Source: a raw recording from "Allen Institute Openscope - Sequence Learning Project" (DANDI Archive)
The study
Head-fixed mice on a running wheel passively watch three 2 s natural movie clips (A, B, C) while two-photon microscopy images four visual cortical areas. It asks whether cortical neurons come to predict a trained sequence (A-B-C), and whether this is common to several areas.

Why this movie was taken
It samples the random-order block after 500 A-B-C repeats (two earlier training sessions on record), 65 min into the session. Awake female mouse, 148 days, Cux2-CreERT2;Camk2a-tTA;Ai93; primary visual cortex, 169 µm deep. GCaMP6f in upper-layer excitatory neurons brightens when a cell fires. Left: fluorescence; right: same field, dF/F against each pixel's median in this clip (0 to +74%), so steady activity is hidden. Flickering speckle is noise. 142 frames, about 0.42 s apart, four raw frames averaged; 1.21 µm pixels; motion-corrected, smoothed. Stimuli, back to back, 2 s each (- is grey screen), from -1.2 s: - C A - C C C - C C B B - - A B B - - - C A - A - A - A - A C. Running (cm/s, 3 s means from 0 s): 22 21 13 1 0 10 29 23 16 3 6 20 7 1 0 0 0 22 29 15.

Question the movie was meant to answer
Which cells, if any, change fluorescence, when, and is this related to clips, grey screen or running?

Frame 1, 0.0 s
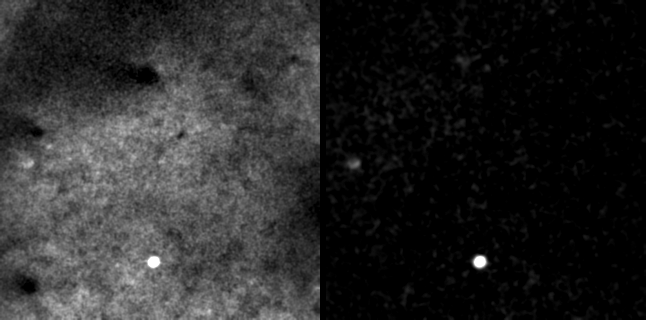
This is layer 2/3 of primary visual cortex, where excitatory neurons receive visual input from layer 4 and the thalamus, exchange signals with one another, and project to higher visual areas. When a neuron fires, calcium enters through voltage-gated channels and binds GCaMP6f, whose brightness typically outlasts a spike burst by several hundred milliseconds. Dense dendrites and axons probably supply the diffuse fluorescence, while blood vessels, which carry no indicator, probably leave the dark spots and shadows. At 169 µm, most neurons blend into this haze unless they fire.

After 500 A-B-C repeats, random order tests whether neurons follow the clip itself, its trained context, or the animal's behaviour. Running matters because in mouse V1 locomotion and arousal often raise responsiveness.

The mouse is now running at about 22 cm/s before a grey screen, 1.2 s into its 2 s. Activity is sparse: one compact, soma-sized source is far above its own median, saturating the dF/F scale, so this neuron has probably just fired a strong burst. A second, toward one edge of the field, is weakly elevated. The rest of the population shows no clear rise. Without earlier frames, the burst could be spontaneous, running-related or left over from the preceding stimulus.

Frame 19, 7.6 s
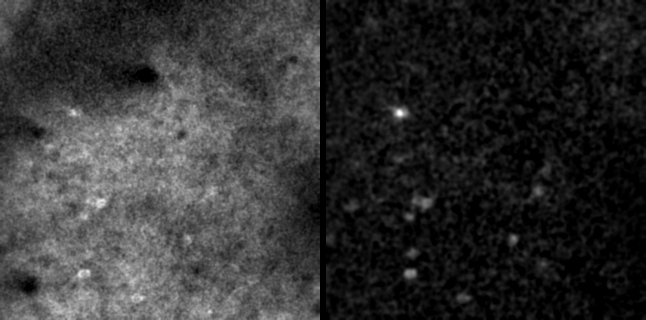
Different sparse sets of neurons fire in turn, while mean running speed stays near 21 cm/s for the first 6 s. Speed alone therefore doesn't readily explain the turnover. The initial bright neuron stays saturated for the rest of the grey screen and falls only once C begins, reaching baseline by 2.1 s, so it probably kept firing in grey and stopped at the clip's onset. Late in C two adjacent cells are active, one leading the other. In A, a cell on one side of a small vessel brightens first, then its neighbour just below the vessel, and both are at baseline as grey returns.

The weak edge neuron from the first frame brightens at 0.4 s and reappears at 6.3 s, again late in grey, so it may favour grey, though two sightings cannot exclude spontaneous firing. A lower neuron turns on in the frame that meets C's onset (6.7 s) and saturates 0.4 s into C, too close to the boundary to say whether C started it.

Now, 0.8 s into C, it is fading as several other somata become active together, one strongly. The dimmer cell of the earlier C pair appears active again; its brighter partner does not, so any C preference is tentative. The diffuse haze also rises, probably from neuropil activity.

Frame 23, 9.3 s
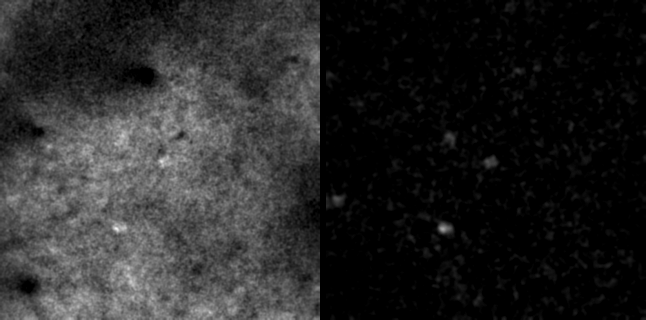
Small groups of neurons fire in succession through the first C of this run, suggesting that each responds to a different moment of the clip rather than to C as a whole. The strongest cell at 7.6 s has lost about half its signal by 8.0 s, when a different soma brightens. By 8.4 s that one has faded too, and the brighter cell of the adjacent pair seen late in the earlier C peaks, 1.6 s into this clip and close to its earlier timing. Its partner is only weakly active just before. That repeat makes late-C content a plausible drive for this neuron, though on two trials. A cell near the edge of the field stays active from 7.6 to 8.4 s, consistent with longer or repeated firing.

By 8.8 s, as the second C begins, activity is low. At 9.3 s, 0.5 s into it, a new soma is clearly active. Another, faintly raised since 8.4 s, spans the clip boundary, so it is not simply an onset response.

The diffuse signal also falls as the mouse slows from about 13 to 1 cm/s. Lower arousal may be quieting the neuropil, but repeated-clip adaptation or the clip's content could contribute.

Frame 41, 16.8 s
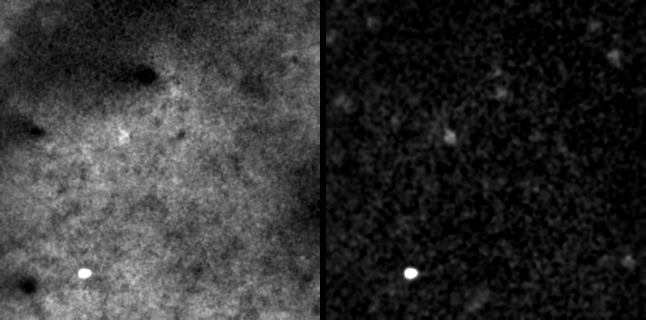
Neurons keep firing while the mouse is nearly still (about 1, then 0 cm/s until 15 s), so running isn't required for strong V1 responses. The lower neuron that fired around C's onset at 7 s, quiet at 9.3 s, saturates the dF/F scale from late in the second C, through the whole third, and 0.2 s into grey. It is nearly silent by 14.3 s and bright again at 15.6 and 16.8 s after C returns, with running now at a mean of 10 cm/s. GCaMP6f decay alone would not sustain this, so it probably fires repeatedly during C, with the grey-onset signal partly residual calcium. Its silence at 9.3 s argues against a response to every moment of C.

Two weaker cells, one near the large vessel and one near the field's edge, brighten around the end of successive Cs, so they may follow the clip's last moments. A fainter central neuron at 9.3 s brightens strongly at 15.6 s, 0.5 and 0.8 s into C, and is at baseline in grey.

Grey is not silent: at 14.3 s two other somata saturate. One has nearly faded by 15.6 s; the other, dimmer, persists into C. Delayed offset responses, spontaneous firing or, after training, expectation could explain them; one trial cannot separate these.

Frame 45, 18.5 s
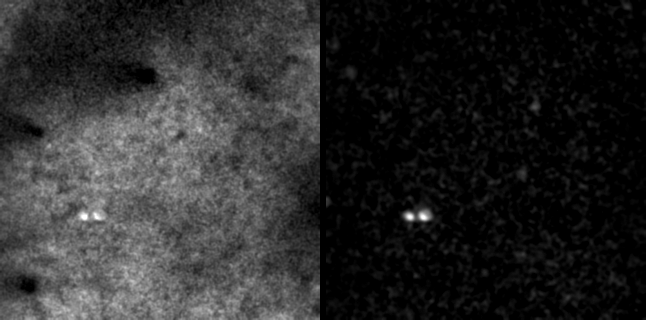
Activity passes from one small group of neurons to another during this second consecutive C, again more like cells tuned to moments within the clip than to C as a whole. The very bright neuron fades from 16.8 s and is gone by 18.1 s, as expected if it stopped firing near the clip boundary. It stays silent at 1.3 and 1.7 s into C although it fired late in an earlier C, so its C response is unreliable. A central neuron, distinct from the one that fired at 15.6 s, peaks at 17.2 s and fades by 18.1 s, while two others are clear in only one frame each.

Late in C, two neighbouring neurons then fire strongly, one by 18.1 s and its partner by 18.5 s. They are the pair seen late in the first C, firing at the same phase and in the same order; the second of them also fired alone late in C at 8.4 s. This supports phase-locking to the clip, though the pair stayed quiet in the Cs between, and shared input remains possible.

Running has resumed (mean 10, then 29 cm/s) without recruiting somata across the population, so arousal alone doesn't readily explain such selective firing.

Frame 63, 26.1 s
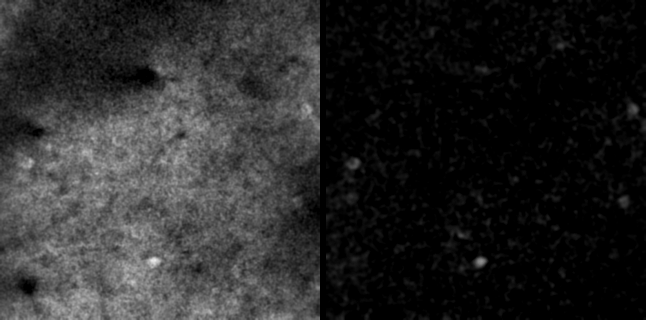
Activity shifts with the stimulus again, and this stretch gives the clearest candidates so far for B-preferring neurons. The late-C pair is silent by 19.8 s, when another cell saturates the dF/F scale 1.0 s into B. That cell is at baseline 0.2 s into the second B, saturates again at 1.1 s and is gone 0.8 s into grey. The dip and return imply fresh spiking in each B, probably driven by the same mid-clip content. Two further cells, an upper and a central one, fire only near the end of both Bs (1.8-1.9 s), so the clip's later part has its own responders. Two trials are few.

In grey, the neuron that was saturated in the grey at the start of the movie returns: quiet in B, it saturates from 23.6 to 25.7 s and is much dimmer by 26.1 s, with the screen still grey. It had not fired in any clip between, so it probably prefers grey while the mouse runs, without reporting grey steadily. An edge cell fires more briefly around 24.8 s. A fainter soma is active late in B, nearly vanishes, then returns, so it seems less tied to the clip.

Fast running (29, 23, then 16 cm/s) brings no widespread firing.

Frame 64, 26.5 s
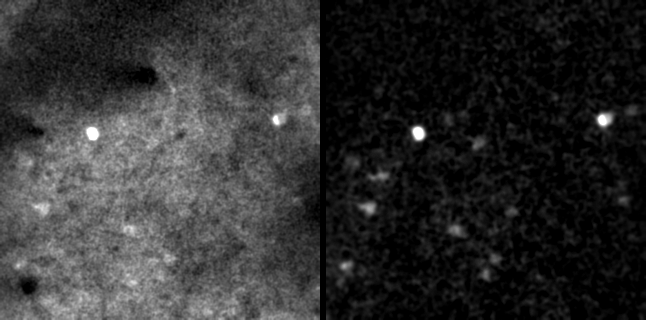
Two neurons fire strongly while the screen is still grey, 3.7 s after the second B ended and about 0.3 s before A, so A is unlikely to have driven them. Both were at baseline at 26.1 s and now saturate the dF/F scale, as expected from fresh spike bursts within about 0.4 s. They are the same two cells that fired together in grey around 14 s, which suggests a shared source of input or a recurring internally generated event. Several dimmer sources rise with them, some soma-sized and others irregular, which may be dendrites or partly focused cells. Spontaneous activity, or a change of behavioural state as the mouse slows (mean 16, then 3 cm/s), seems more likely than stimulus drive, and the mouse was nearly still in the earlier grey. Expectation of A is possible but hard to support in random order, and a clip other than A followed that time.

The cells active at 26.1 s meanwhile dim sharply, including a ring-shaped one whose nucleus excludes GCaMP6f. The haze rises, probably from neuropil activity; the background pattern keeps its fine structure, so a change of focus need not be invoked.

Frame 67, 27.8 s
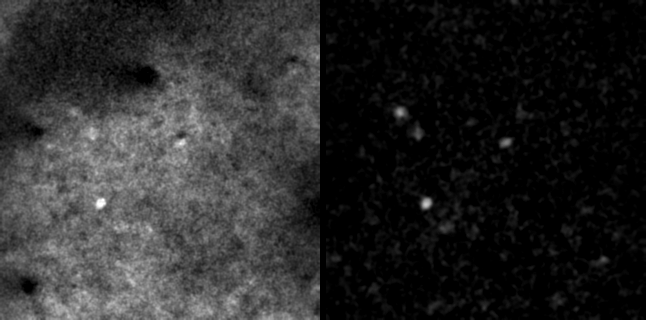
Clip A has begun (26.8 s), and activity passes from the grey-period neurons to a new small group. The edge neuron bright before A dims by 26.9 s and is gone at 27.3 s; its partner still saturates at 26.9 s, then nearly fades by 27.8 s, consistent with GCaMP6f decay after firing stops. Another cell is clear only at 26.9 s, too close to onset to assign to A.

One neuron, only faintly raised at 26.9 s, saturates 0.5 s into A, with a thin process, probably a dendrite, extending from its soma, then begins to dim. A second, upper neuron brightens alongside it and persists. These two also fired together 0.8 s into C at 7.6 s and stayed silent in the first A, so they are not simply A cells. By 1.0 s into A, the cell just below a small vessel is moderately active. It fired at the same phase in the first A, making it the best A-preferring candidate, though on two trials.

The haze in dF/F falls as the mouse slows to a mean of 3 cm/s, probably through quieter neuropil, but selective firing continues.

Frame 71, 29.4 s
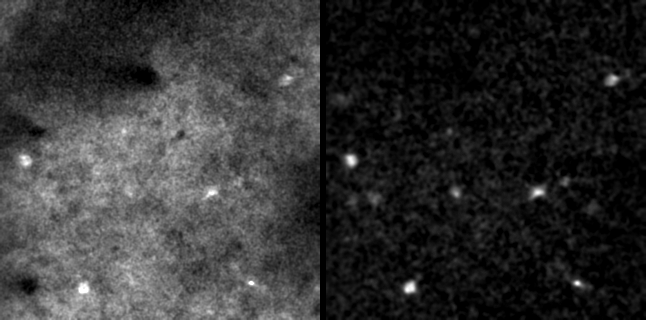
Clip B now recruits several neurons together, one of them for the third B in a row, soon after the activity driven during A dies away. The A-preferring candidate beside the small vessel is gone by 28.2 s, and the brightest mid-A neuron has faded by 28.6 s, so both probably stopped firing around mid-clip. Late in A, one neuron near the edge brightens briefly. It is fading 0.2 s into B, when its immediate neighbour begins to rise, and the population is almost silent.

By 0.6 s into B, that neighbour and about five other sources are strongly active together. The brightest is the lower cell that fired in mid-clip in both earlier Bs, now preceded by A instead of C or B, so B's content explains it better than context. Others include an angular soma with probable proximal dendrites and a smaller source that may be a dendrite or a partly focused cell. The haze rises too, suggesting broader neuropil input.

A to B is a trained transition, but strong activity follows B's onset, so visual drive is a simpler explanation than anticipation. Mean running is only 3 cm/s, so fast running isn't needed for this recruitment.

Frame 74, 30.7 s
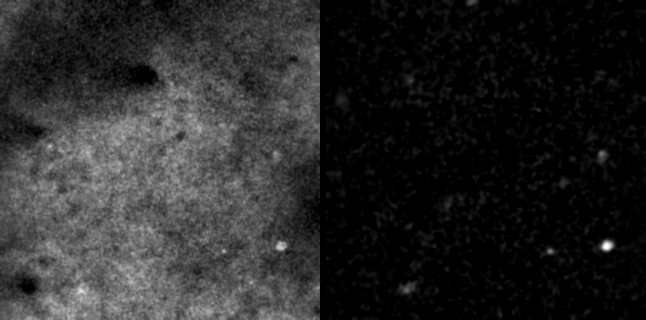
The group recruited early in B breaks up cell by cell, which suggests these neurons follow different moments of the clip rather than B as a whole. The angular soma, the left-edge neuron and the upper edge cell are already fading 1.1 s into B and nearly gone by 1.5 s, as expected if each fired only a brief burst. The lower neuron instead brightens further at 1.1 s, stays strong at 1.5 s and is dim by 1.9 s, so it probably kept spiking into mid-clip. It is the same cell that peaked 1.0-1.1 s into both earlier Bs and was silent in the A and grey between, which makes this the third repeat of a phase-specific B response.

Late in B, a different neuron, faint at 1.5 s, saturates at 1.9 s, with two weaker sources beginning to glow. The upper late-B cell of the earlier Bs stays silent this time, so not every response repeats. The haze falls again, consistent with quieter neuropil. The mouse runs only slowly (means 3, then 6 cm/s), so speed does not readily explain this handover. The second B, about to start, tests whether it repeats.

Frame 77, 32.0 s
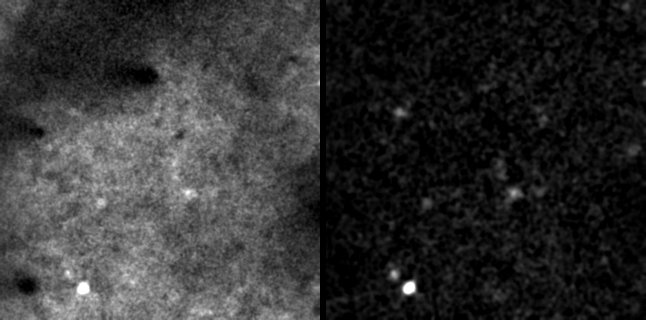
The second B brings back the mid-clip neuron at the same phase for the fourth B out of four, the best evidence so far for a response to specific B content. The late-B cell falls from saturation to near baseline 0.3 s into this clip, so its burst was brief. The lower neuron, back near baseline by then, is strong at 0.8 s and saturated at 1.2 s. Fresh spiking is needed for this rise. Its four peaks fall 1.0-1.2 s into B whether C, A or another B came before, so clip content explains it more simply than the trained A-B order.

The first B's strong early group returns only in part: the upper edge cell is moderately active at 0.8 s and the angular soma weakly, while the left-edge neuron stays dark. Other cells flicker on singly, then a close neighbour of the lower neuron and a central cell brighten by 1.2 s. Adaptation, trial variability or the changed context could explain the weaker recruitment. The haze rises slightly, probably from neuropil input, with running still slow (mean 6 cm/s).

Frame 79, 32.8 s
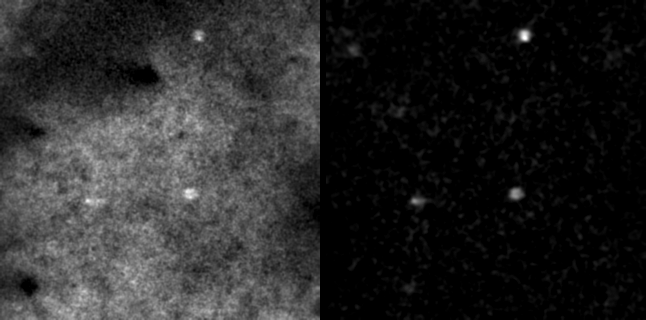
The second B ends with one group of neurons handing over to another, as activity moves on from the mid-clip response. The lower neuron drops from saturation to moderate by 1.6 s into B and is almost dark as grey begins at 32.8 s, so it probably stopped firing shortly after its peak. Every B so far has shown this mid-clip transient ending with the clip, strengthening the case for phase-specific drive. Its close neighbour goes silent sooner.

An upper neuron emerges at 1.6 s and strengthens by 32.8 s, too early for grey to have recruited it. It is the cell that fired at the end of the two earlier consecutive Bs, so with three of four Bs it probably follows late-B content. The central cell that accompanied it then brightens by 1.2 s this time and persists to the boundary, so it probably kept spiking. An elongated source, bright only at 32.8 s, lies beside the faint round cell seen at 32.0 s and may be a separate soma with a dendrite.

The haze falls again, probably through quieter neuropil as the clip ends.

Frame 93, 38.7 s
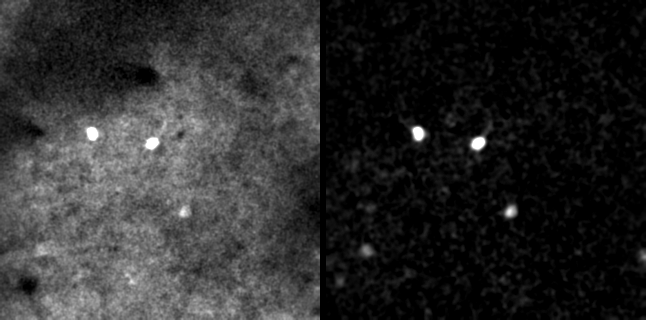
The cortex generates its own sparse activity through 6 s of unchanging grey, and one neuron leads it. The upper, central and elongated sources active at the end of B are dark by 33.7 s, consistent with calcium clearing after their bursts. The neuron that saturated in the grey at the start and at 23.6-25.7 s is then active again at 33.7 s, silent at 34.9 s, back at 35.8 s, saturated at 36.6 s and gone by 38.7 s. It has stayed silent in the clips, so it prefers grey, but its returns require fresh spiking and it doesn't report grey steadily. The edge neuron seen late in earlier greys also fires strongly at 37.4-37.9 s.

By 37.9 s several scattered somata are active. One of these, a neuron that burst in grey around 14 and 26.5 s, saturates by 38.3 s beside a newly active cell with a probable dendrite, before C at 38.8 s. Vessel shadows barely change, which argues against a focal shift.

Near silence at 34.9 s falls in faster running (mean 20 cm/s), and the recruitment in slower running (7 cm/s). Spontaneous recurrent activity or a state change seems likelier than anticipation of a randomly ordered C.

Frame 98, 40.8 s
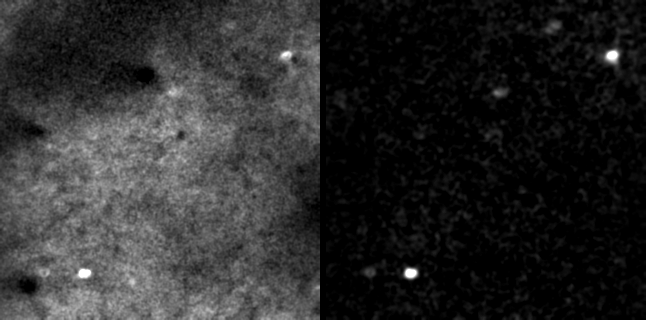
Clip C takes over from grey-period activity, recruiting few neurons at different moments. The two neurons that saturated before C still shine 0.3 s into the clip and are dark by 40.0 s, consistent with GCaMP6f decay after a burst, without lasting drive from C. The lower soma that fired through several earlier Cs, faint at 39.1 s, climbs through 39.5 s to saturation at 40.0 s and stays bright to the clip's end, so it probably spikes repeatedly. It has been silent in B and in the grey since, so this return supports a C preference, although it missed some Cs and its onset varies.

Late in C, a dim, ring-shaped neighbour joins it; the adjacent pair of earlier Cs lies elsewhere and stays silent. A cell near the large vessel flares at 40.4 s, 1.6 s into C, as it did in earlier Cs, and fades. Another, beside a small vessel, saturates at 40.8 s, at the C-to-A boundary and too early for A to have driven it; it too fired at the end of earlier Cs. The end of C thus has its own repeating responders.

With mean running falling from 7 to 1 cm/s, this is again selective firing without fast locomotion.

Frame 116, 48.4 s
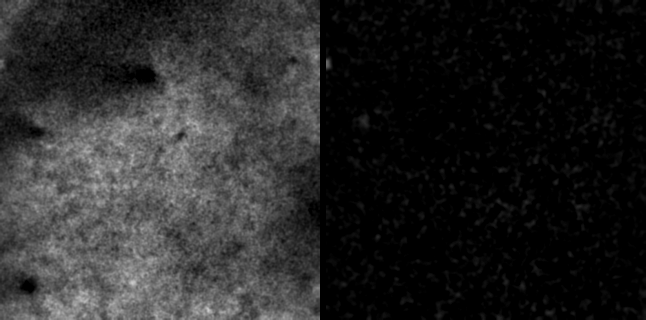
Clip A now recalls the same small ensemble twice, the clearest stimulus-linked repetition of several cells so far. The neurons active at the C-to-A boundary are dark by 42.1 s, when a central neuron and one at the field's lower edge are bright 1.3 s into A. Both are at baseline in grey at 43.3 and 44.6 s, then active again 1.0 s into the next A, and gone 0.3 s into grey at 47.1 s. The return requires fresh spiking, and since C preceded the first A and grey the second, A's content explains it better than context.

The cell just below the small central vessel fires slightly before them in both, about 0.5-1.0 s into A (41.7 and 45.4-45.9 s). It is the earlier A candidate and has now fired in all four As. Earlier still, the neuron that burst in grey around 26.5 and 38 s brightens near A's onset both times, so one cell can join clip and grey activity.

The mouse is stationary (mean 0 to 1 cm/s), so running cannot explain the A-to-grey contrast. Grey is nearly silent, with only weak edge activity at 48.4 s: even the grey-preferring neuron of the earlier, running periods stays dark, so stillness may withdraw its drive.

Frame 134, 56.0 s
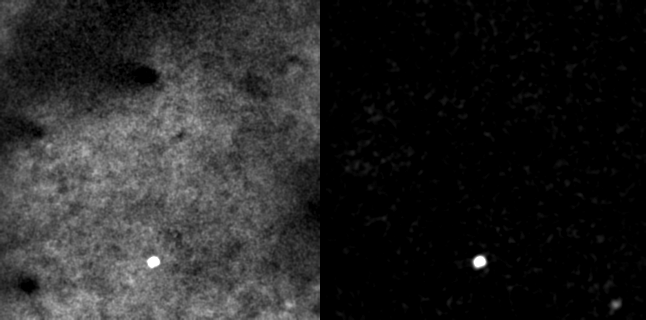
Clip A brings its ensemble back, and one neuron again fires strongly in grey. The cell just below the small central vessel is active 0.7 s into A at 49.6 s with the mouse still, and 0.5 s into the next A at 53.4 s with the mouse running (mean 22 cm/s). It has now fired in all six As and is dark in grey, strengthening the case for A content as its drive. The central and lower-edge neurons saturate together 1.2 s into the first of these As, their third in a row, but stay near baseline in the next, when a brighter cell across the vessel joins instead, as it did in the first A. The ensemble therefore varies, perhaps with running.

The lower neuron that fired in earlier running greys appears as grey and running return (51.3 s), saturates 1.3 s into grey, fades during A and saturates again from 0.6 s into the next grey, which requires fresh spiking. It was silent in the stationary greys just before, so grey seems to drive it mainly during running. Anticipation of A is less likely, since the same cell fires through long greys. Running brings no population-wide rise.

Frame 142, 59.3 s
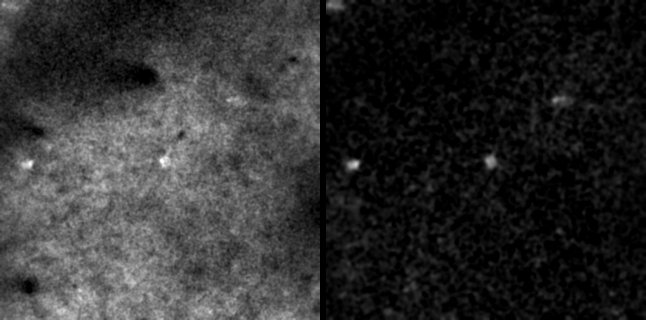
Clip A again recruits neurons beside the small central vessel, with one side leading the other. The cell across the vessel is active 0.4 s into A; by 0.8 s it has faded and its neighbour just below the vessel is bright, then nearly gone by 1.3 s. The lower cell has now fired in all seven As, and the upper led it in three, so they probably follow slightly different moments of A's first half.

The grey-active lower neuron still saturates at 0.4 s, then falls by half within 0.4 s and is gone by 58.5 s. It probably stopped spiking soon after A's onset, perhaps through loss of grey drive or inhibition.

A ring-shaped soma fires at 1.3 s and saturates at 1.7 s; it also fired 1.4 s into the previous A, both times with the mouse running. A left-edge neuron, the one seen in several greys, is bright at the A-to-C boundary, too early for C to have driven it, and then dims. At 0.5 s into C, a central neuron appears at the place and phase of the C candidate of 9.3 s, though it has also been faintly active in A.

Slowing from a mean of 29 to 15 cm/s doesn't readily explain these handovers.

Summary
Layer 2/3 excitatory neurons in this mouse's V1 represent the stimulus sparsely: in most frames only a few somata fire, and membership changes within about half a second. GCaMP6f decay fades each burst, so a cell that goes dark and returns must have fired again. Several cells return with the same clip. A cell just below the small central vessel fires about 0.5-1.0 s into all seven As; central and lower-edge neurons join it in some, at 1.0-1.4 s. A lower neuron peaks 1.0-1.2 s into all four Bs, and an upper one fires late in three. Its close neighbour fires in most Cs, for long stretches (10.5-13.0 s) but with variable onset. Another neuron fires in eight of twelve greys (0.0, 23.6, 36.6, 52.2, 56.0 s) and fades at clip onset. Other grey bursts (14, 26.5, 38.7 s) share members. The diffuse haze is on average lower in grey than in clips, so neuropil probably follows visual input. Selective feedforward drive with trial-to-trial variability, plus recurrent activity in grey, probably explains this.

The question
Largely answered for this minute. Individual neurons clearly change fluorescence, and the A and B cells above repeat with their clip whatever came before. C preferences are real but less reliable: the main C neuron missed the first C, and an adjacent pair fired late in only some Cs. The grey-preferring neuron is the best running-related case: it was silent in the three stationary greys and in one running grey (5-7 s), and active in the rest, all with some running. Otherwise running has no consistent effect: clip responses occur at rest (10-15, 42-50 s) and fast running brings no general rise. In a recording of the same field three days earlier, cells at the three A sites also fired during A with the mouse still; five days later this pairing did not recur, for reasons these clips cannot settle. Too few repeats and no untrained comparison leave sequence prediction untested.

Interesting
1. Neurons fire at particular moments within a clip: mid-B at 1.0-1.2 s in four of four Bs, and early, middle and late cells in A. The population may represent clip time through changing visual features. In other recordings nearly all V1 neurons fire in restricted segments of a movie, also in immobile mice [PMC10619982]. Fairly sure. Align deconvolved activity across all presentations, then scramble clip frames to separate content from elapsed time.

2. Two adjacent somata fire late in C at 2.1-2.5 and again at 18.1-18.5 s, in the same order. They may share inputs or be connected. Yet two other near neighbours prefer B and C separately, so closeness alone does not set tuning. I am confident of the timing, less sure of the cause. Test with session-wide, neuropil-corrected correlations compared with distance-matched pairs, then paired recordings.

3. One neuron fires strongly in unchanging grey, mainly while the mouse runs, and falls silent in clips. It could carry a running signal that patterned input suppresses, or prefer uniform screens. Locomotion raises excitatory activity during grey screens elsewhere too [PMC5030095]. The firing is clear; its meaning is not. Compare running and still greys across the session, with pupil size and clips of graded contrast.

